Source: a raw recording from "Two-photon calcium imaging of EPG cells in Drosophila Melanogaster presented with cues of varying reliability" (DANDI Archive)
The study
The authors ask how the reliability of direction cues shapes the head-direction signal, and how cues are combined and learned. EPG neurons are head-direction (compass) cells; their axons tile the protocerebral bridge, each half of which maps the full circle of directions.

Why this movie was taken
It is from a final block with a bright stripe as the only cue, after a block pairing stripe and wind. The stripe is in closed loop: it moves with the fly's own turns. A head-fixed adult female (fly 35, 60D05/GCaMP7f) walks on an air-supported ball. GCaMP7f brightens with calcium. The bridge runs across the frame. Top: fluorescence, mean of 12 planes. Bottom: rise above each pixel's 20th percentile in the clip, more smoothed; leftover brain movement also shows there. 183 frames over 59.5 s, about 0.33 s apart (3 volumes averaged), motion-corrected in plane; contrast fixed; scale and orientation not recorded. The clip was the one with most turning of three random stretches. Cumulative heading (degrees): 0 at 0 s, -97 at 9 s, -110 at 15 s, -149 at 22.5 s, -131 at 30 s, -183 at 42 s, -207 at 48 s, -156 at 49.5 s, -235 at 54 s, -169 at 55.5 s, -252 at 58.5 s.

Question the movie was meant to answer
Where in the bridge is EPG calcium activity, does it change over time, and how does it relate to the fly's heading?

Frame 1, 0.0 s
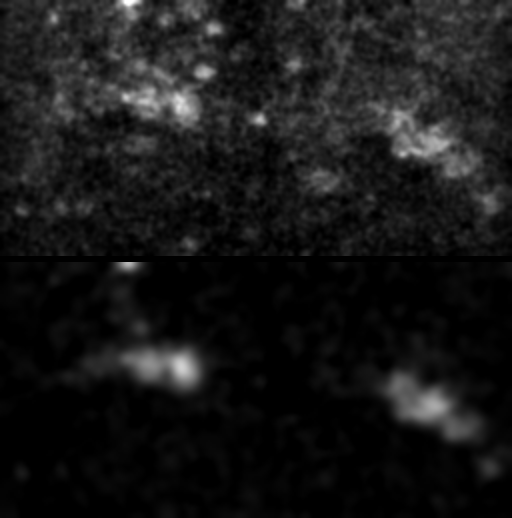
EPG neurons hold the fly's sense of direction as one localized bout of activity. From other work, each EPG neuron has its dendrites in one wedge of the ring-shaped ellipsoid body and sends its axon to one glomerulus of the protocerebral bridge, so a single bump on the ring appears as two, one per bridge half. Local excitation and broad inhibition keep the bump compact, PEN neurons push it round as the fly turns, and ring neurons bring in visual and wind cues through plastic inhibitory synapses. Here only the stripe remains after training with wind, so the test is whether stripe and self-motion together keep the bump tied to heading.

At heading zero the network is already in this state: GCaMP7f reports raised calcium in one cluster of neighbouring glomeruli per half, with the arbors between them and toward the ends much quieter. One cluster is strongest at its edge nearest the midline, while its partner sits farther out in its own half. This offset fits the two halves repeating the compass in the same order, rather than as mirror images. Bright spots off the bridge are probably cell bodies or other neurites. One frame cannot give the bump's offset from the stripe; that needs turns.

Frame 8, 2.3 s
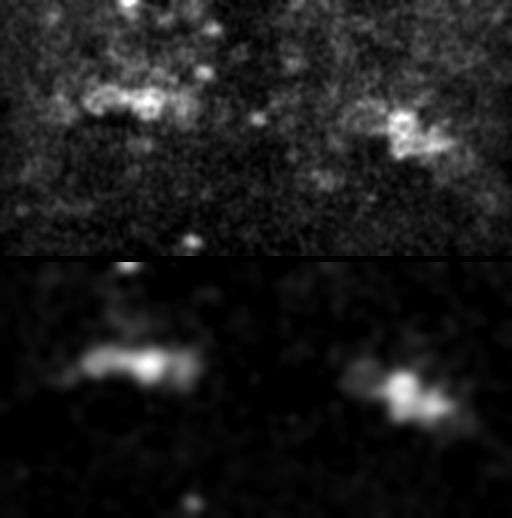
The EPG bump makes a small move along the bridge, the same way in both halves, and then holds. In one half the cluster's innermost glomerulus dims while its outer neighbours brighten; in the other, calcium falls at the outer end and rises toward the midline. This parallel shift supports the repeated map. The glomeruli stay in place and trade brightness, so brain movement is a poor explanation.

Most of the shift occurs by 1.0 to 1.3 s. Because the trailing glomeruli stay moderately active for another second, the bump is probably truly several glomeruli wide, not just blurred by slow GCaMP7f decay.

One glomerulus is roughly 45° of the compass, and averaged over the active cells the bump moves a little over half of that, about 25 to 30°. The recorded heading rises to +12° at 1.5 s, so this is probably a small turn in the positive direction, away from the larger negative turn that follows by 9 s. It fixes the sign of the map: positive turns carry activity outward in the first half and toward the midline in the second. Probably the turn made PEN input unequal between the halves, exciting EPG neurons on one flank while inhibition quieted the other; the moving stripe could push the same way. A spot off the bridge also begins to brighten, perhaps an EPG cell body.

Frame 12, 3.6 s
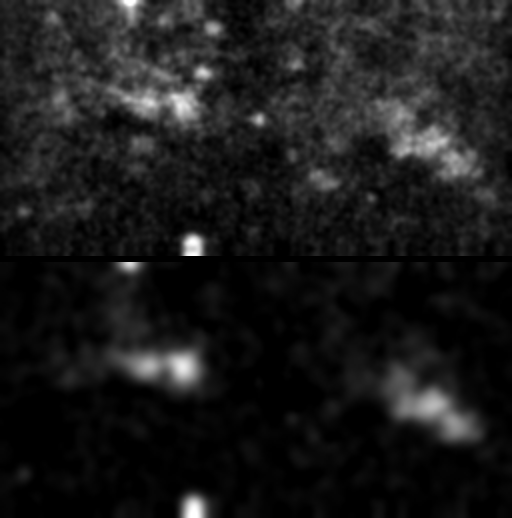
The EPG bump reverses and returns to where it began. Activity now runs toward the midline in the first half and outward in the other, opposite to the move just before. In the first half the outermost active glomerulus falls to about half by 2.9 s as the innermost of the cluster takes the peak again. In the other half the peak passes outward by 3.3 s, and the next glomerulus out is still filling at 3.6 s. The glomeruli left behind lose much of their calcium within about a second, so GCaMP7f decay blurs the bump only modestly.

The heading turns back from +12° at 1.5 s to −21° at 3.0 s, so PEN drive probably flipped to favour the other flank. The bump's net shift from the start is close to zero at 3.6 s, while the heading has already passed its starting value, so the bump trails the fly by roughly 25°; circuit lag or a small change of offset could explain that.

Peak calcium also falls, mainly in the outward-moving half. Activity may be spread across more cells during the move, though a slight change in depth could do the same.

The off-bridge spot brightens strongly while the bridge itself does not shift, so a cell body filling with calcium is likelier than sideways brain movement, though at the field edge a depth change remains possible.

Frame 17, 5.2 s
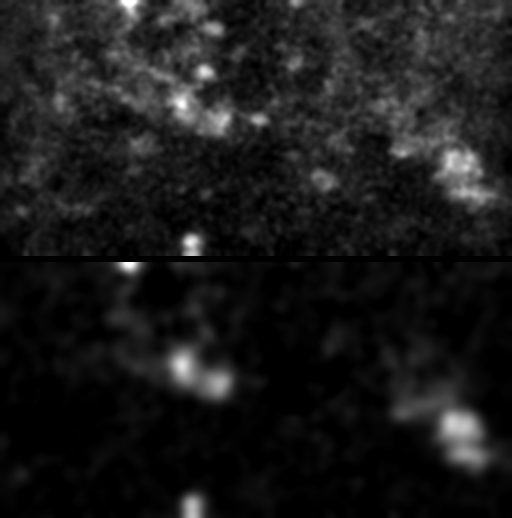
The EPG bump holds for about a second, then steps about one glomerulus past its starting position, in the direction of the negative turn. Until 4.6 s the same glomeruli stay active in both halves. By 4.9 s, a quiet glomerulus nearer the midline has lit up in one half as its outer neighbour fades; in the other half, the peak passes outward and the next glomerulus begins to fill. By 5.2 s the bump is about two glomeruli wide in the first half, with only a faint trailing remnant, and somewhat broader in the other.

A pause followed by a fast, matched step suggests a brief turn, with unequal PEN drive to the two halves, rather than slow drift. The recorded heading is −33° at 4.5 s and −37° at 6 s, so little turning coincides with the step itself. The bump had been trailing, and the step brings it to about −48°, close to the heading; a late catch-up, perhaps helped by the stripe, is therefore possible.

The net shift since the start is about one glomerulus, as a turn of this size predicts.

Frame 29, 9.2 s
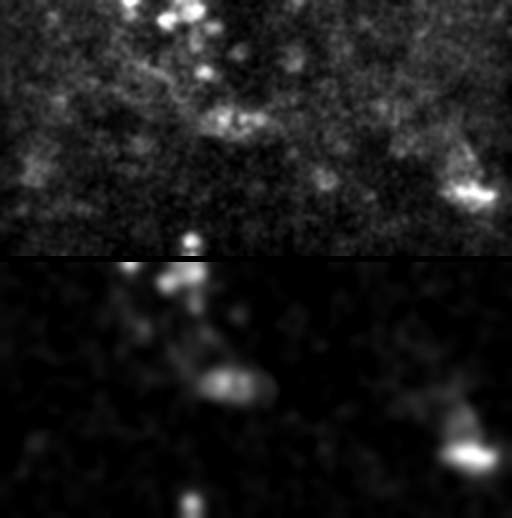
The EPG bump slips back briefly, then advances past its earlier position. From 5.2 to about 7 s, calcium spreads back to the trailing glomerulus in both halves while the leading one dims, somewhat under half a step. By 7.8 s the earlier pattern is back. By 9.2 s the former peak glomerulus in the inward-moving half has lost most of its calcium and activity sits next to the midline, while the outward-moving half concentrates its calcium at its outermost end.

The advance accompanies the fastest turn so far, from −53° at 7.5 s to −97° at 9 s, so PEN drive probably pushed the bump on, with the moving stripe possibly helping. The net shift since the start is now about two glomeruli, or 90°, so bump and heading agree. The slip back has no counterpart in the recorded heading, which goes from −37° at 6 s to −53° at 7.5 s; it may be a turn too brief to be sampled, jitter, or the bump settling after its late step.

A cluster of off-bridge spots lights up during the last step, with a faint strand at 8.5 s running toward the bridge; these are probably cell bodies and neurites of newly recruited EPG neurons. A faint glow at the inward-moving half's outer end may be the start of wrapping.

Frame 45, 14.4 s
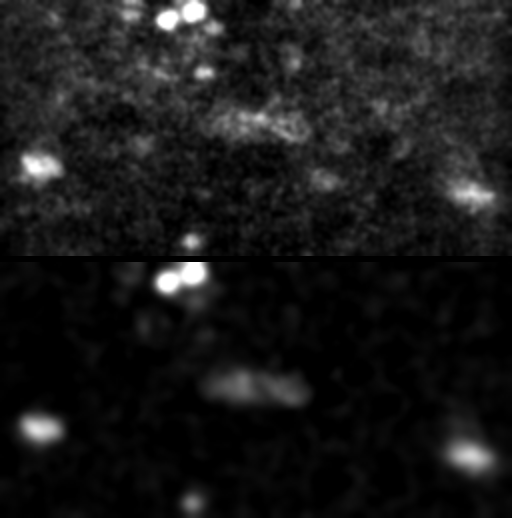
The EPG bump weakens while the fly barely turns, and begins to cross the seam of the map. The outward-moving half's outermost glomerulus falls to about half its calcium by 13.4 s, and the peak beside the midline also drops by about a third. Over the same time the outermost glomerulus of the other half lights up, faintly at 11.8 s and strongly by 14.4 s. Beside the midline, activity spreads into the next glomerulus, probably the inner end of the outward-moving half. The bridge's ends are neighbours on the ring, so this is most likely one bump straddling the seam rather than two competing ones.

The heading stays between −97° and −101° from 9 to 13.5 s. In other work EPG bump amplitude rises with turning speed (PMC5440168, PMC9729112), so the dimming probably reflects weaker drive in a fly that has nearly stopped turning. The slow creep onto the seam in that pause is less than one glomerulus and may be drift.

The crossing is uneven. Near 13.4 s the new end glomerulus dims while trailing arbors partly recover in both halves; then the end glomeruli of both halves brighten together by 14.4 s, just as the heading starts to change toward −110° at 15 s. The bump's total shift stays within about 20° of the heading.

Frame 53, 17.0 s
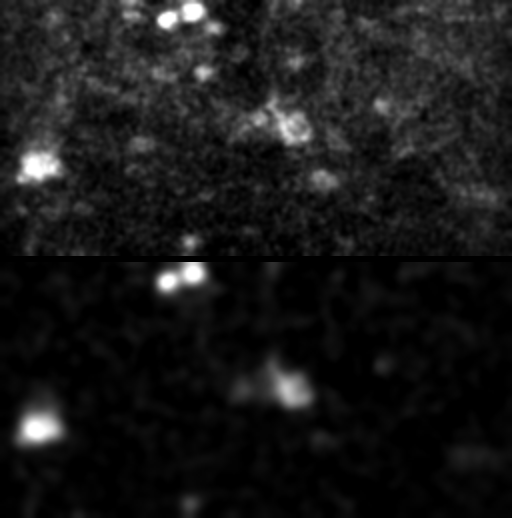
The EPG bump tips across the seam of the map, after one last step back. At 15.4 s the trailing side briefly wins: calcium drops in the newly lit outer glomerulus of the inward-moving half and in the inner glomerulus of the other half, while the old outermost glomerulus of that half strengthens. By 15.7 s the bump straddles the seam again, and by 16.0 s it tips forward. The old outermost glomerulus collapses and is nearly quiet by 16.7 s, while its own half's innermost glomerulus and the opposite half's outer one strengthen and stay active.

Both halves switch together, so one bump has probably passed from one end of each repeated map to the other. The handover falls within the turn from −110° at 15 s to −144° at 16.5 s, so PEN drive from that turn is the likeliest cause, with shared inhibition silencing the old position; stripe input could also contribute. The bump moves about one glomerulus for a turn of 34°. Calcium also becomes stronger and more compact at the new end than it was before the turn.

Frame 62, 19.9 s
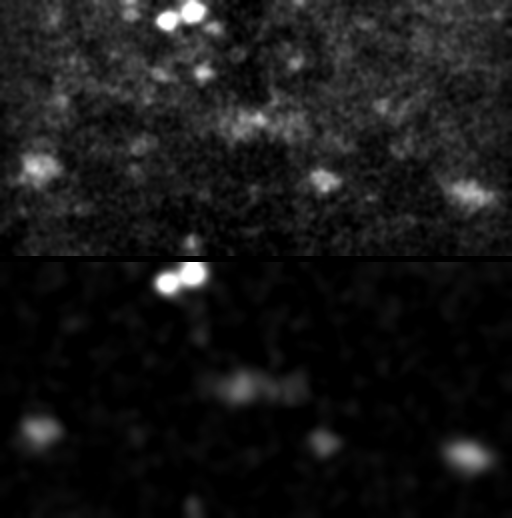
The EPG bump slips back onto the seam it has just crossed, as the fly turns partly back. Until 18.0 s the bump mostly holds on the far side. By 18.3 s the neighbouring arbor across the midline has strengthened and the old outermost glomerulus of the outward-moving half glows again, and by 19.0 s that glomerulus is strongly active. Meanwhile the opposite outer glomerulus and the outward-moving half's innermost one dim. To 19.9 s both ends share the activity, with a weaker, broader peak beside the midline.

The heading goes from −144° at 16.5 s to −137° at 18 s and −126° at 19.5 s, so this matched reversal is one bump following a turn back, probably because PEN drive favoured the other direction. The bump moves nearly a glomerulus, about 35 to 40°, for 18° of turn, so one position on the ring may exchange for its neighbour more abruptly than the heading changes. A depth shift fits poorly, because adjacent arbors trade brightness. A spot below the inner bridge also brightens; its identity is unclear.

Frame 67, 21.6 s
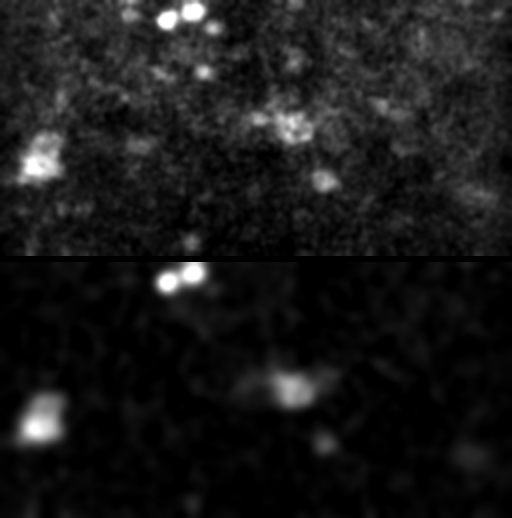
The EPG bump crosses the seam again as the fly turns on. Until 20.9 s it holds its straddling position, with both outer ends of the bridge and the arbors flanking the midline moderately active. By 21.2 s the outward-moving half's innermost glomerulus and the opposite half's outermost one brighten together, while the old outermost glomerulus fades to about a third by 21.6 s. The next glomerulus in from the newly active end then lights up, and a fainter glow appears beyond its partner, so the bump has moved slightly past its earlier far-side position.

The heading goes from −126° at 19.5 s to −146° at 21 s and −149° at 22.5 s. Most of that turn precedes the matched step, so the bump appears to hold and then catch up within about 0.7 s, as if the network resists leaving one position until PEN drive, possibly with the stripe, outweighs it. The step is about one glomerulus for some 20° of turn. GCaMP7f also reports a stronger, more compact bump; in other work bump amplitude rises with turning (PMC5440168), though sharing activity across the seam may have diluted it before.

The bright off-bridge pair barely changes, so it does not follow this step; its signal is saturated on this display and could hide a response.

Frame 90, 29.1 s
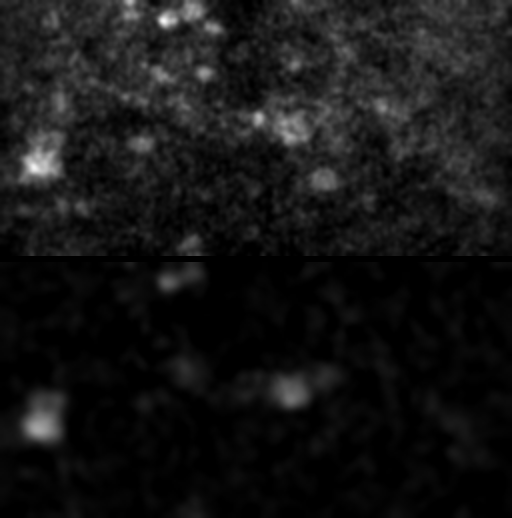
The EPG network now holds its direction while its activity weakens. For 7.5 s the bump stays past the seam, in the outer glomeruli of one half and just beside the midline in the other, which shows the recurrent circuit keeping a stable position. After about 22.9 s GCaMP7f falls in both clusters, to roughly half by 27.8 s. The recorded heading stays within 7° from 22.5 to 28.5 s, so weaker drive in a fly that is not turning is a likely cause, since EPG activity rises with turning in other work (PMC5440168). The inactive tissue around the bridge keeps its brightness to within about 5%, so a depth change is unlikely to explain the drop.

Between 25.5 and 27.8 s the next glomerulus forward takes a larger share in both halves, then loses some of it by 29.1 s: at most about half a step, too small and too late to follow a recorded turn, so it is probably drift.

From about 28 s, while the bump is weakest, a faint second rise appears in both halves, three to four glomeruli away on the trailing side, at about a fifth of the main peak. Weaker inhibition from a dim bump may let distant EPG neurons become slightly active, though so faint a signal is uncertain.

The off-bridge pair also fades, one spot first. It may be somata of EPG neurons the bump has left, with slow calcium decay.

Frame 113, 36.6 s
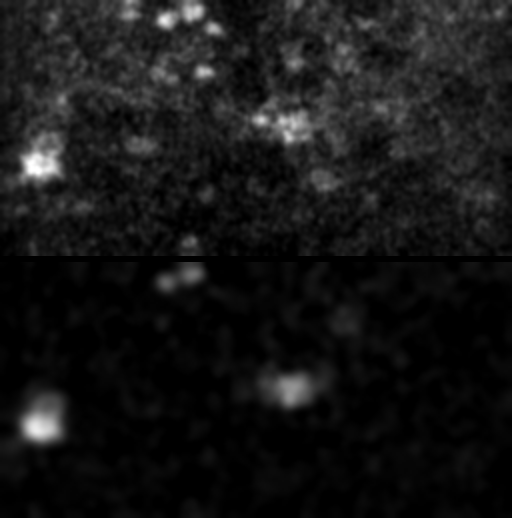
The EPG bump backs up onto the seam once more, then returns and settles. By 30.4 s the outward-moving half's old outermost glomerulus glows again and activity beside the midline spreads into the other half's innermost arbor, while the opposite outer cluster loses its leading glomerulus. This holds to 31.7 s. By 32.7 s the old end is nearly quiet and both leading arbors are back; the bump then stays put to 36.6 s, with calcium in the outer cluster above its 29.1 s level.

Both moves have a turn behind them. The heading goes back from −142° at 28.5 s to −131° at 30 s, stays there to 31.5 s, and then turns to −156° by 33 s, after which it holds within 6°; PEN drive of opposite sign probably caused the retreat and the return. The retreat, nearly one glomerulus, is larger than the 11° turn. Because the bump had crept ahead of the heading during the preceding pause, it may also have corrected that error, with stripe input a candidate for pulling it back.

The off-bridge pair brightens sharply during the retreat and fades over several seconds afterward, strengthening the idea that these are somata of EPG neurons tuned near the seam, with slower calcium clearance than their bridge arbors.

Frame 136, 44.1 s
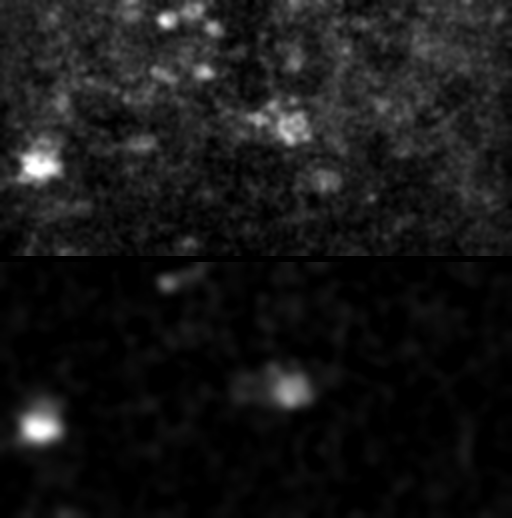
The EPG bump edges forward from the seam in two partial advances, then falls back, each time with the fly's turns. By 40.5 s GCaMP7f rises in the next glomerulus in from the active outer end and in its partner just outward of the other half's innermost arbor. The advance weakens at 41.5 s, returns by 42.8 s, and is lost by 44.1 s, when calcium is again concentrated at the outer end and a faint glow appears across the midline.

The forward phase accompanies a turn from −150° at 36 s to −183° at 42 s, and the retreat a turn back to −148° at 43.5 s, so PEN drive probably moved the bump both ways. The advance is a little under half a glomerulus, about 20°, and the retreat slightly more than half, both smaller than the 33 to 35° turned. A bump that sits mainly in one glomerulus and lends only part of its activity to the next could undershoot in this way.

The off-bridge pair fades during the advance, and one spot brightens on the retreat, further supporting seam-tuned EPG somata.

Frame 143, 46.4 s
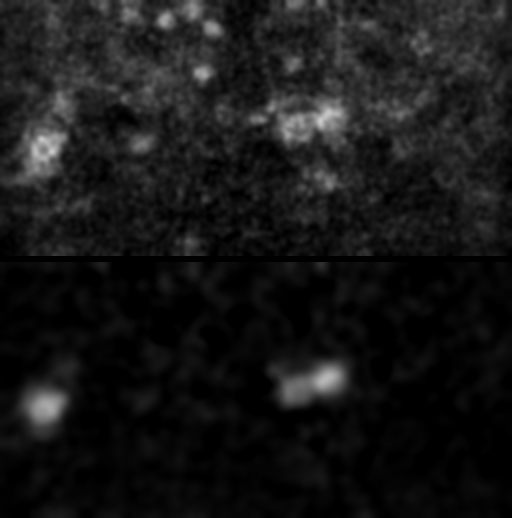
The EPG bump recovers from its retreat and advances nearly one glomerulus away from the seam, in the direction of the turn. At 44.5 s calcium starts to spill from the outermost glomerulus into its inner neighbour, and by 44.8 s the two share it, while the other half's next glomerulus outward has lit up beside the one near the midline. The quick matched recruitment fits a brief turn unbalancing PEN input. The handover then runs slowly: by 46.4 s the outermost glomerulus has lost most of its calcium, and in the other half the peak has passed to the outward neighbour.

Peak GCaMP7f falls at the outer end, perhaps because activity is shared across more cells. The heading turns from −148° at 43.5 s to −187° at 45 s and −203° at 46.5 s, fast at first and then more slowly, much as the bump does. The bump's shift of about three quarters of a glomerulus, some 35°, is in the right direction and somewhat less than the 55° turned.

The off-bridge spot fades within about two seconds as the bump leaves the seam, again fitting a seam-tuned EPG soma.

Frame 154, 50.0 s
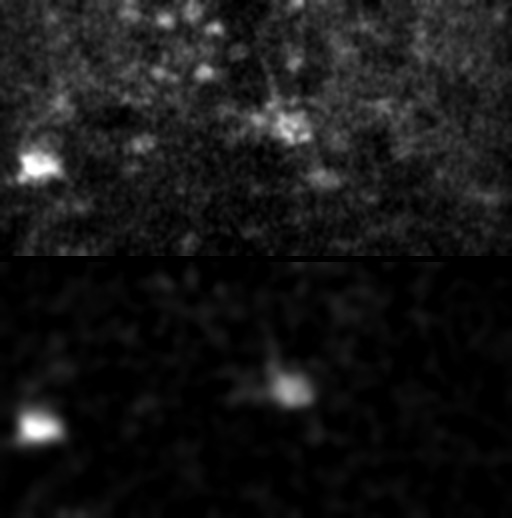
The EPG bump swings forward, then quickly back, with a close match to heading on the return. GCaMP7f rises in the third glomerulus from the active outer end by 47.1 s and peaks there at 47.7 s, while the other half favours its outward arbor. By 48.4 s the second glomerulus leads again, and by 50.0 s calcium is compact and bright in the outermost glomerulus and confined beside the midline in the partner half.

The reversal accompanies a turn back from −207° at 48 s to −156° at 49.5 s, probably as PEN drive flips between halves; the stripe moves too, so it could contribute. The retreat is a little over one glomerulus, about 55°, which fits the 51° turned. The forward swing of about half a glomerulus has no such partner, since the recorded heading goes only from −203° at 46.5 s to −207° at 48 s; a brief unsampled excursion, a late response to the preceding turn, or overshoot are possible. The bump ends near where it lay at −149° (22.5 s), so the offset between bump and heading has changed little in between.

A faint strand meets the leading arbor at 47.7 s, and another reaches the near-midline arbor at 50.0 s; these are probably neurites of whichever EPG neurons are active.

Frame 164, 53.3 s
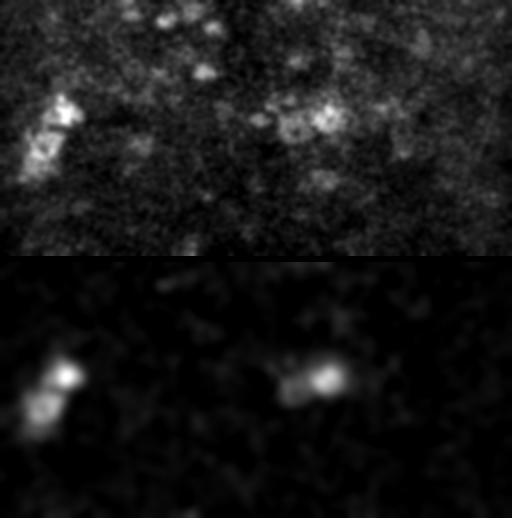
The EPG bump leaves the seam again, first creeping and then jumping, as the fly turns on. Until 50.7 s calcium stays compact in the outermost glomerulus. From 51.0 s its inner neighbour fills and shares the activity, and by 51.7 s a weak glow appears just outward of the partner half's near-midline arbor. This mixed state holds to 52.6 s. By 53.3 s the third glomerulus leads, the second still shares and the outermost keeps only a remnant, while the partner half's peak has passed to its outward neighbour.

The heading changes slowly at first, from −156° at 49.5 s to −162° at 51 s and −183° at 52.5 s, and then fast, toward −235° at 54 s, so the creep and the jump follow the two phases of one turn. Averaged over each half's active cells, the bump has moved about one glomerulus, or 40°, roughly what a turn still in progress predicts. The two halves agree to within about half a glomerulus; each samples the ring in 45° steps, offset by 22.5° from the other in the connectome (PMC9477501), so they need not show identical patterns. The matched jump within 0.7 s suggests a fast turn making PEN drive unequal, with shared inhibition quieting the trailing cells; the moving stripe may reinforce it. The bump's return to the arbors used near −207° supports a roughly stable offset.

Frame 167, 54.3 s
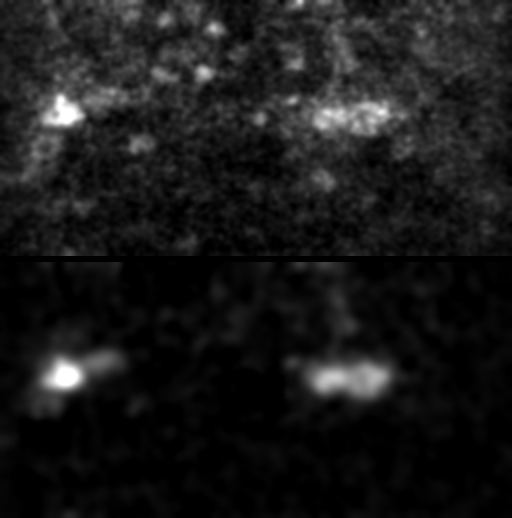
The EPG bump pushes on by most of another glomerulus, reaching farther from the seam than at any time since it crossed. Trailing cells fall silent first: the second glomerulus from the active outer end fades steadily while the third brightens, and in the partner half the near-midline arbor is almost quiet by 53.9 s. Then, within a single frame, the fourth glomerulus begins to glow and the partner's next outward arbor rises to share the peak. This matched recruitment is probably fast PEN drive ahead of the bump, with shared inhibition clearing its rear.

The new position fits the heading of −235° at 54 s, beyond the −207° that held the bump one step back. From −156° the shift is now roughly two glomeruli in one half and one and a half in the other, close to the 79° turned. The last recruitment, seen just after 54 s, may include circuit or GCaMP7f lag. A faint strand joining the partner's active arbors is probably a neurite of active EPG neurons.

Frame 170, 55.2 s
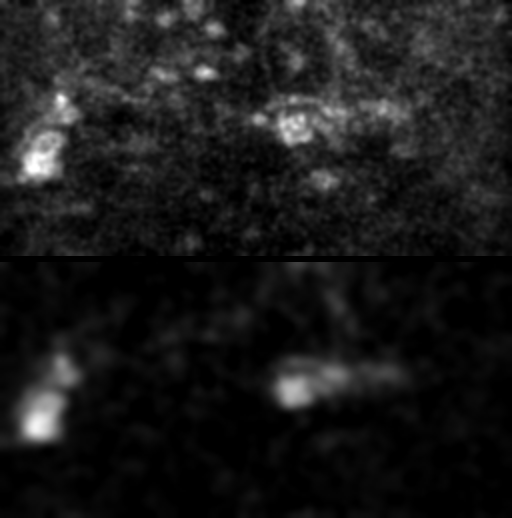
The EPG bump swings back toward the seam as the fly reverses its turn, from −235° at 54 s to −169° at 55.5 s. At 54.6 s it is still at its far position, with the fourth glomerulus from the active outer end slightly brighter. By 54.9 s the fourth fades, the second refills and the partner half's near-midline arbor lights up. By 55.2 s the third has fallen to less than half, the outermost leads with the second sharing, and the partner's peak is back beside the midline, leaving a weaker trail outward.

This matched retreat within about 0.6 s probably reflects PEN drive flipping between the halves, with shared inhibition silencing the cells just left; the moving stripe may help. The rapid loss in the third glomerulus argues against the bump being merely smeared by GCaMP7f decay.

The shift is about one and a half glomeruli in one half and one in the other, or some 55°, not far short of the 66° turned. The bump sits about half a glomerulus short of where it lay near −156°, further supporting a stable offset.

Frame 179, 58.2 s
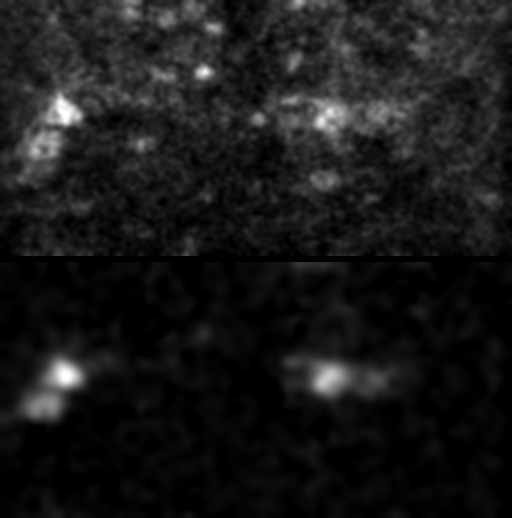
The EPG bump swings away from the seam once more as the fly turns from −169° at 55.5 s to −200° at 57 s and on toward −252° at 58.5 s. Until 56.2 s the retreat settles: the outermost glomerulus stays bright, the third fades further and the partner half narrows beside the midline. By 56.9 s the third glomerulus and the partner's next outward arbor refill together, probably as PEN drive flips again. Calcium is then spread over three glomeruli with a lower peak. By 57.2 s the second glomerulus leads in the outer cluster and the partner has passed its peak outward; the third takes over by 58.2 s, with the outermost nearly quiet.

Averaged over their active cells, the two halves move in step, so they behave as two readings of one bump. Apparent leads of a single glomerulus in one half are expected because the halves sample the ring at positions staggered by 22.5° (PMC9477501).

The shift by 58.2 s is about one glomerulus, some 45°. The fly is still turning and the bump elsewhere follows by a few tenths of a second, so it is not surprising that it has yet to reach its −235° position.

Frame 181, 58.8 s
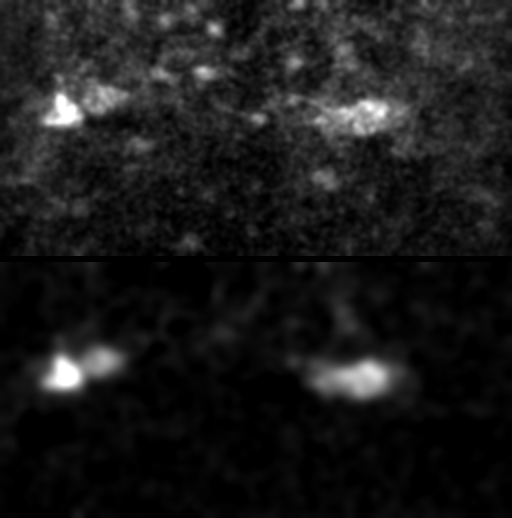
The EPG bump completes its swing away from the seam, as forward cells switch on and rear cells switch off almost together. By 58.5 s the fourth glomerulus from the active outer end has lit up while the second drops to less than half, and by 58.8 s the second is nearly quiet. The third stays the peak and brightens. In the partner half, calcium first evens out across two arbors, then passes to the outward one, leaving a dimmer trailing shoulder. PEN drive from a fast turn probably recruits the leading cells as shared inhibition clears the rear; the moving stripe may help. The higher GCaMP7f signal fits stronger drive during turning.

From its position near −169° the bump has now moved nearly two glomeruli in one half and somewhat less in the other, about 70°, close to the 83° turn to −252°. Activity still shifting after 58.5 s could reflect lag or continued turning. Since the stripe moves with the fly, this agreement cannot separate visual from self-motion drive.

